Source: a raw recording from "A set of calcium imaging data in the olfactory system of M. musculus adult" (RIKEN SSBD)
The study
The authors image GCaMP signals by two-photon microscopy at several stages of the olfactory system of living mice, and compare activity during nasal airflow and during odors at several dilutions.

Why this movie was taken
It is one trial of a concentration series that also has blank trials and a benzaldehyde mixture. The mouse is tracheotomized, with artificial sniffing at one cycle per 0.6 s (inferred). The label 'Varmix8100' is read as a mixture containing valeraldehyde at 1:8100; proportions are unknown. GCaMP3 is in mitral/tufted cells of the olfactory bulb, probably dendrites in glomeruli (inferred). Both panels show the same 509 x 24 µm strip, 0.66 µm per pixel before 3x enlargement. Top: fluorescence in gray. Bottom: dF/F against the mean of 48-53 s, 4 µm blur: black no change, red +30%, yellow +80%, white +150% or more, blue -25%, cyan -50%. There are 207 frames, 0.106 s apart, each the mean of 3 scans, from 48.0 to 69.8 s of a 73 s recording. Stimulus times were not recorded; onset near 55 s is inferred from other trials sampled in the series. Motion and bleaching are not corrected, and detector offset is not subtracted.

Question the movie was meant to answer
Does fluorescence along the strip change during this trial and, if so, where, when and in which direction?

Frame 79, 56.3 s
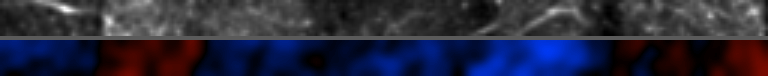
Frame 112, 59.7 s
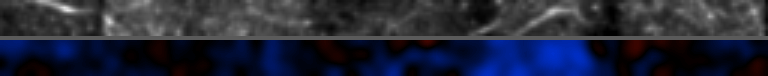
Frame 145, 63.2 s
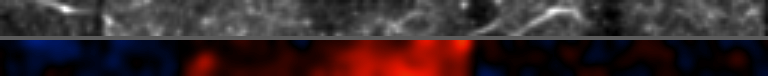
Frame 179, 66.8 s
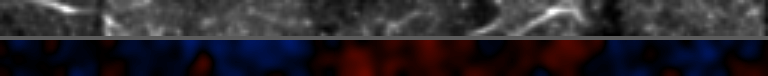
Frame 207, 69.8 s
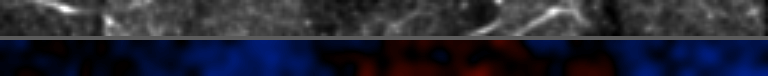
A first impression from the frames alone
Glomerular tufts that were suppressed during the inferred odor window then fire a strong, delayed burst. Seen: both zones sit below baseline after about 55.2-56.0 s, creep up from about 60.5-61 s, and peak near 62.3 s (dim zone about 40% on average, spots near 70%; farther half about 24%). The farther half is back near baseline by 63.2 s, while the dim zone lasts to about 64.3 s. The arch tufts, suppressed more deeply, show no comparable burst, so burst size does not simply follow depth of suppression. Inference: circuit rebound at odor offset is one reading. Another is unmasking in the mixture: if one component antagonises the receptor and clears faster than an activating one, excitation would appear only during washout. A third is slow receptor input. Two neighbouring glomeruli sharing a suppression-then-burst sequence but with different durations is the most distinctive event here.

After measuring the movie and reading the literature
One smell-relay zone fires when odor probably ends
In one mouse, one zone of nerve branches in the brain's first smell centre brightened sharply for a few sniffs at the probable end of the odor in 4 of 4 odor trials, with similar jumps at strengths 81-fold apart, and about ten times less in the single no-odor trial.

What cannot be tested comes first. Valve times are unrecorded, all odor trials seem to share one duration, and receptor axons were not imaged here. Offset timing is inferred, and mechanism is untested.

What is seen: mitral/tufted dendrites in one dim zone, probably a glomerulus, brighten at about 62 s in 4 of 4 odor trials. Steps are 0.249, 0.294 and 0.284 across 81-fold dilution of the valeraldehyde mixture and 0.221 in the benzaldehyde mixture, against 0.027 in the only blank. Every one of 38 columns across the zone takes part in each odor trial, and none does in the blank. The spatial pattern repeats (profile correlations 0.84-0.91; blank 0.07).

The neighbouring half-patch is weaker evidence. Its step in the main movie, 0.115, is close to the blank's 0.090, and its rise in benzaldehyde, 0.093, is below the blank's 0.114. I therefore do not support a two-glomerulus, odor-specific burst.

Timing favours odor offset. In valeraldehyde 1:100, two strongly driven zones fall fastest at 61.12 and 61.23 s as the dim zone rises at 61.23 s; in benzaldehyde the match is within about one sniff. The blank brightens slightly and broadly at about 61.5 s, as if a valve switched. This helps the clock, but warns that a mechanical or solvent cue contributes.

'Suppressed, then bursts' needs refining. Mean fluorescence has nearly recovered before the burst. What persists is loss of sniff rhythm: rms 0.016-0.021 in 4 of 4 odor windows, below all windows outside odor (0.029-0.054), and unchanged in the blank. The arch is suppressed most, yet ends lower, so depth of suppression alone does not set burst size.

Could processing have made it? Three-scan averaging and my sniff averaging blur times by up to about a sniff but cannot create a zone-limited step. The baseline window scales dF/F, and the unsubtracted detector offset makes amplitudes underestimates, possibly unequal between zones. The excerpt ends at 69.8 s, so tails are truncated. In-plane shifts are tiny; axial motion was not measured.

Against rebound: at 1:100 the zone stays high at 67-69 s (+0.20, +0.36), as residual odor might cause. Against simple washout: the rise is no later at high concentration. Published suppression is mostly mirrored in glutamate input, so recovery of receptor input fits as well as a bulb circuit.

Offset responses are known in mitral cells (nearest, PMC4219419) and in juxtaglomerular cells with durations varied (PMC3578271). What is left is a zone-wide dendritic case, with step size nearly independent of concentration, in one mouse with one trial per condition. The likely source paper was unavailable and may plot these traces.

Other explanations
1. Unmasking as a mixture clears, or excitation by residual odor: about 20%.
For: at 1:100 D creeps up in odor and stays high at 67-69 s (+0.20 and +0.36, against +0.03 and +0.04 in dilute trials).
Against: the rise is no later at 81-fold higher concentration (61.23 against 61.86 s); no clear onset burst.
Needed test, not available: single components.

2. Valve, airflow or solvent transient: about 10% as main cause of D, likely a substantial contributor to P.
For: D's step hardly depends on concentration; the blank brightens at about 61.5 s, with P's step 0.090 against 0.115 in the main movie.
Against: D's blank step is 0.027 against 0.221-0.294. Whether the blank used the same valve and solvent is unknown, so a solvent odor is not excluded.

3. Slow response locked to onset: about 7%.
Against: timing varies by about one sniff over 81-fold dilution and matches the fall of driven zones. Needed test, not available: different durations.

4. Motion, focus, bleaching or processing: under 3% for D. Shifts are small, and D's zone repeats in 4 of 4 odor trials. Axial motion is not measured.

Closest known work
Nearest: PMC4219419 (opened): mitral cells occasionally show off-responses (citing Davison and Katz 2007; Kato 2012), none in almost 1000 external tufted cell-odor pairs. Same: offset responses of principal cells. Differs: single somata. Left as new: a whole dendritic zone, with similar step size over 81-fold dilution.

PMC3578271 (opened): juxtaglomerular neurons with OFF calcium responses, proven with three durations, and post-odor rebound spiking in 4 of 7 inhibited neurons. Same: offset and rebound. Differs: interneurons, and duration was tested there.

PMC6397952 (opened): some mitral/tufted cells signal concentration change; most lower their rate for decrements. Differs: spikes, and response scales with step size.

PMC8059884 (opened): suppressive mitral/tufted calcium nearly always accompanied by suppressed glutamate signal; supports an input-level origin of suppression. No offset burst in passages read.

PMC7335155 (opened): widespread antagonism in receptor neurons; makes unmasking plausible. No offset burst in passages read.

PMC11908152 (opened; no match for offset or rebound), PMC5890244 (opened) and PMC13116878 (opened): nothing relevant to odor offset in the passages read.

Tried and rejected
File 28 was not in the list. First script failed, rerun as a check. Exponential fits to falling zones were unstable (tau 0.45-6.25 s, one negative); no clearance time claimed. Burst profile correlations, cut off in a check, were recomputed: 0.91, 0.84 and 0.91 for the odor trials, 0.07 for the blank. Gray-panel percentages not used because that panel is contrast-clipped. The claim that P's burst is as odor-specific as D's was dropped after a check. 'Arch shows no comparable burst' was narrowed: its step equals P's. Sniff damping is not unique to D: A drops too in 3 of 3 valeraldehyde trials.

